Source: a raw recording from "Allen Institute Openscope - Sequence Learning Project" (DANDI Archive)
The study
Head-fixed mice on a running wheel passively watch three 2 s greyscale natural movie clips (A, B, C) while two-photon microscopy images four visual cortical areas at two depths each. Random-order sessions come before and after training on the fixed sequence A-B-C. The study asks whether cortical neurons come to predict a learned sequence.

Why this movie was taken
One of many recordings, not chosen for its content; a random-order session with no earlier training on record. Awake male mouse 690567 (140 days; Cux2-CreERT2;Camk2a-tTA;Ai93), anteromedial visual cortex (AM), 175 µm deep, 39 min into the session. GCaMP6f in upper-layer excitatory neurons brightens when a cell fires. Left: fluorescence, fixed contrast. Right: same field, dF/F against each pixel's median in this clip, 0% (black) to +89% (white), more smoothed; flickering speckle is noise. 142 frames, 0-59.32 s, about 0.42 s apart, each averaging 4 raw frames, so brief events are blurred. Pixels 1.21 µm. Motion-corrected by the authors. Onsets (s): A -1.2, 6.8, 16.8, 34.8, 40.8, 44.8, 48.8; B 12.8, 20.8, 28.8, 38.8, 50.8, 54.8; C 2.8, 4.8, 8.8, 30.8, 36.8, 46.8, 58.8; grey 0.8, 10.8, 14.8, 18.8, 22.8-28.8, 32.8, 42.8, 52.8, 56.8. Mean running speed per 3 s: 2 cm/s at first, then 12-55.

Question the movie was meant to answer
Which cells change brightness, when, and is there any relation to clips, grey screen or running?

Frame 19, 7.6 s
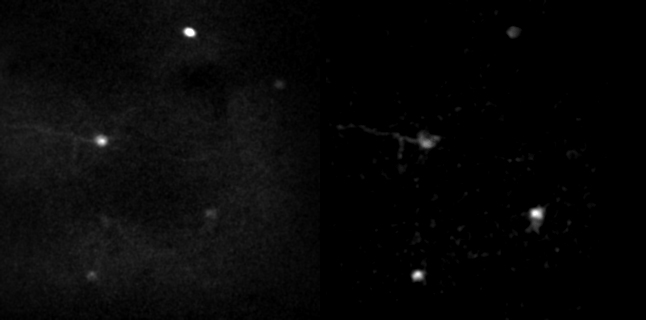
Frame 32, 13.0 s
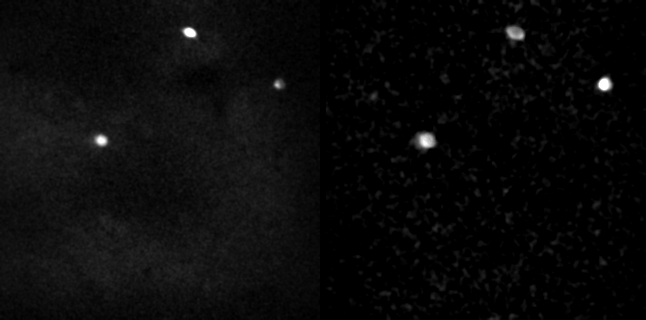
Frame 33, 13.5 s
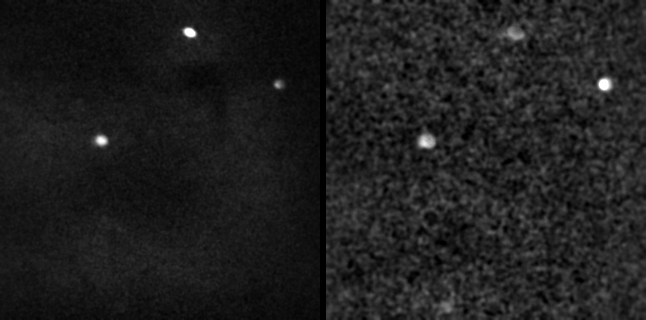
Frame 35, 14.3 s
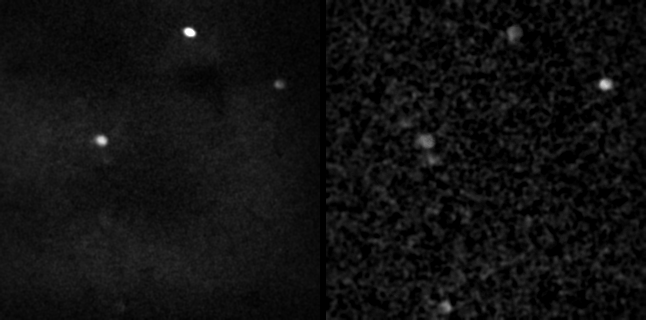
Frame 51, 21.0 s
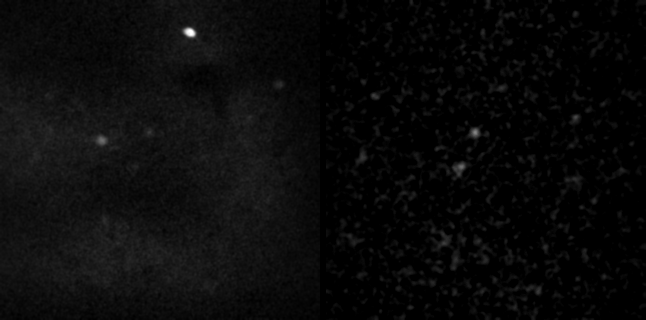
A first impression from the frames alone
The top neuron's dF/F starts as a ring with lit processes, then becomes a filled soma. Seen: at 1.7, 11.8, 29.0-29.4 and 57.2 s the soma's rim and processes are raised while its centre is weaker. At 3.4, 13.0, 30.3 and 59.3 s the processes have faded and the soma looks filled. The notes report the processes but not this change in the soma. Known: indicator inside the nucleus reports calcium more slowly than indicator in the cytoplasm, and long-lasting or strong expression can fill the nucleus. Inference: the cytoplasm may carry the burst and a slower nuclear signal may follow. The cell's high baseline would then partly be stored nuclear signal and not tonic firing. Detector saturation at the centre could give a similar ring.

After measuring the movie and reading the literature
A neuron's bright rim fades before its centre
In one very bright mouse cortical neuron, in six of six bursts measured, the edge of the cell body brightened proportionally more than the centre and then faded faster, so a ring seemed to turn into a filled spot; whether the slow centre is the nucleus is untested.

The decisive tests are missing: no nuclear marker, z-stack or full-rate recording was available. What can be said concerns one neuron.

In six of six bursts, the edge of this bright soma gained proportionally more fluorescence than its centre, then lost it faster, so a ring evened out. In the five bursts with measurable soma decay the order was always dendrite, rim, centre: about 0.3-0.7, 0.7-2.1 and 0.9-2.5 s to half. Compared at equal centre brightness, 12 of 12 rising frames were more ring-like than falling ones. In what appears to be the same neuron five days later it was 7 of 7. The effect is not exclusive: two other bright neurons in the field lean the same way by about a third as much (5 of 6 and 6 of 9 frames), and one revisited neuron does not (1 of 2).

A detector ceiling is unlikely, because rings appear when the centre is far below levels it reaches elsewhere. A fixed baseline alone fails the level-matched test. Running does not explain it, because it recurs near rest.

The nuclear interpretation is only partly supported. For it: the raw soma is brightest in the middle, some other neurons in the dataset are resolved as donuts, and the rim exceeds the centre on all sides. Against it: centre and rim rise together within the time resolution, decay lengthens smoothly inwards, and the centre does not clearly overtake the rim in this movie. A model with a uniform soma, a fast surround and two pixels of blur reproduced most of the ring profile. Several dark sectors outside the soma argue that the fast part is a thin shell, not only dendrites, but a shell does not prove a nucleus. I put the nucleus-filled account at about 50% and blurred shell or dendrite signal at about 43%.

Processing matters. Averaging four raw frames would hide a short onset lag, spatial smoothing turns compartments into gradients, and division by each pixel's median makes the ring; the raw image has none. A one-minute excerpt gives six bursts. Smoothing and division could have produced the ring's shape from a fast surround. They do not by themselves make the decay differ, but they cannot tell where the fast signal sits.

The high baseline is not shown to be stored nuclear signal: it nearly halved between 33.7 and 40.4 s, centre and rim together.

The record is silent and no project paper was found. The nearest paper opened, PMC9699699, already describes nucleus-filled GCaMP neurons and slowed signals under prolonged expression. Only the within-soma, burst-by-burst description of one cell is left. Its practical use is a caution: a whole-soma trace of this cell may overstate burst duration.

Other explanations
1. Blur of a fast peripheral or dendritic signal into a soma with otherwise uniform kinetics: about 43%. In a simulation, a uniform soma at 0.45 plus a surround at 1.0, smoothed by 2 px, gave 0.46, 0.47, 0.48, 0.51, 0.55, 0.61, 0.67 outwards, close to the measured burst at 1.7 s, 0.44, 0.45, 0.48, 0.51, 0.57, 0.61, 0.64. No nucleus is needed. Against: that surround should extend evenly (0.58 predicted at r 3.5), but several sectors read only 0.28-0.33 at r 3.2-4.2 while their rim is 0.59-0.73, so a thin fast shell is still required. A fast sub-membrane shell around slower bulk cytoplasm also fits. 
2. Detector saturation at the centre: about 2%. At 29.0 s the ring is present with the centre at 0.23, though the same pixels reach 0.52. Raw counts could not be inspected. 
3. Display clipping: rejected for the centre's dF/F, which stays below the 0.89 limit; some rim pixels do clip at the strongest bursts, which would weaken the ring, not create it. The left panel is clipped. 
4. Fixed high baseline with identical kinetics: rejected as the whole account by the level-matched test, though it may explain the rim's larger dF/F. 
5. Motion: about 3%. Crescents at 13.9, 45.0 and 45.4 s suggest small shifts, and centroids moved up to about 0.5 px between burst frames (clipped display); z-motion cannot be measured. Against: recurrence near rest in the second session and a rim on all sides.

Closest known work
Nearest opened: PMC9699699 (passages read). In vivo GCaMP6m cortical neurons were classed as nucleus-filled or nucleus-excluded; beyond the optimal expression window GCaMP6m signals had wider FWHM and slower on/off rates, with nucleus-filled neurons abnormal earlier. It also shows nuclear accumulation in a GCaMP6f transgenic line (Ai148). Same: filled nuclei and slow kinetics. Differs: compares cells and indicators; the passages read do not compare centre and rim within one soma. What is left as new is only a burst-by-burst centre/rim description in one neuron, seen again 5 days later.
PMC1950097 (passages read): uncaged calcium in cultured hippocampal neurons crosses the nuclear envelope without measurable delay. Consistent with no onset lag here; it also reports no centre-cytoplasm difference during decay, which goes against a simple nuclear account. Differs: dye, culture, no spike bursts.
PMC8060029 (passages read): same genotype among its lines, V1; all 213 recorded neurons nucleus-excluded. Does not measure nuclear signal.
PMC2262942 (opened): no match for 'nucle'. PMC3777791 could not be opened.

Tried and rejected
Absolute-dF ring at 43.3 s: dropped, the frame was clipped. Automated surveys of other cells: too coarse; one missed the main neuron's true centre and both include merged or dim spots; a first version gave no output. Circular-region control on the left neuron showed a ratio near 1 with many clipped peaks; it was replaced by the elliptical, level-matched test, which showed a small effect in the same direction. Blur simulation, run to reject mixing, instead kept it as a strong rival. Searches for in vivo nucleus-versus-rim GCaMP kinetics gave nothing closer.

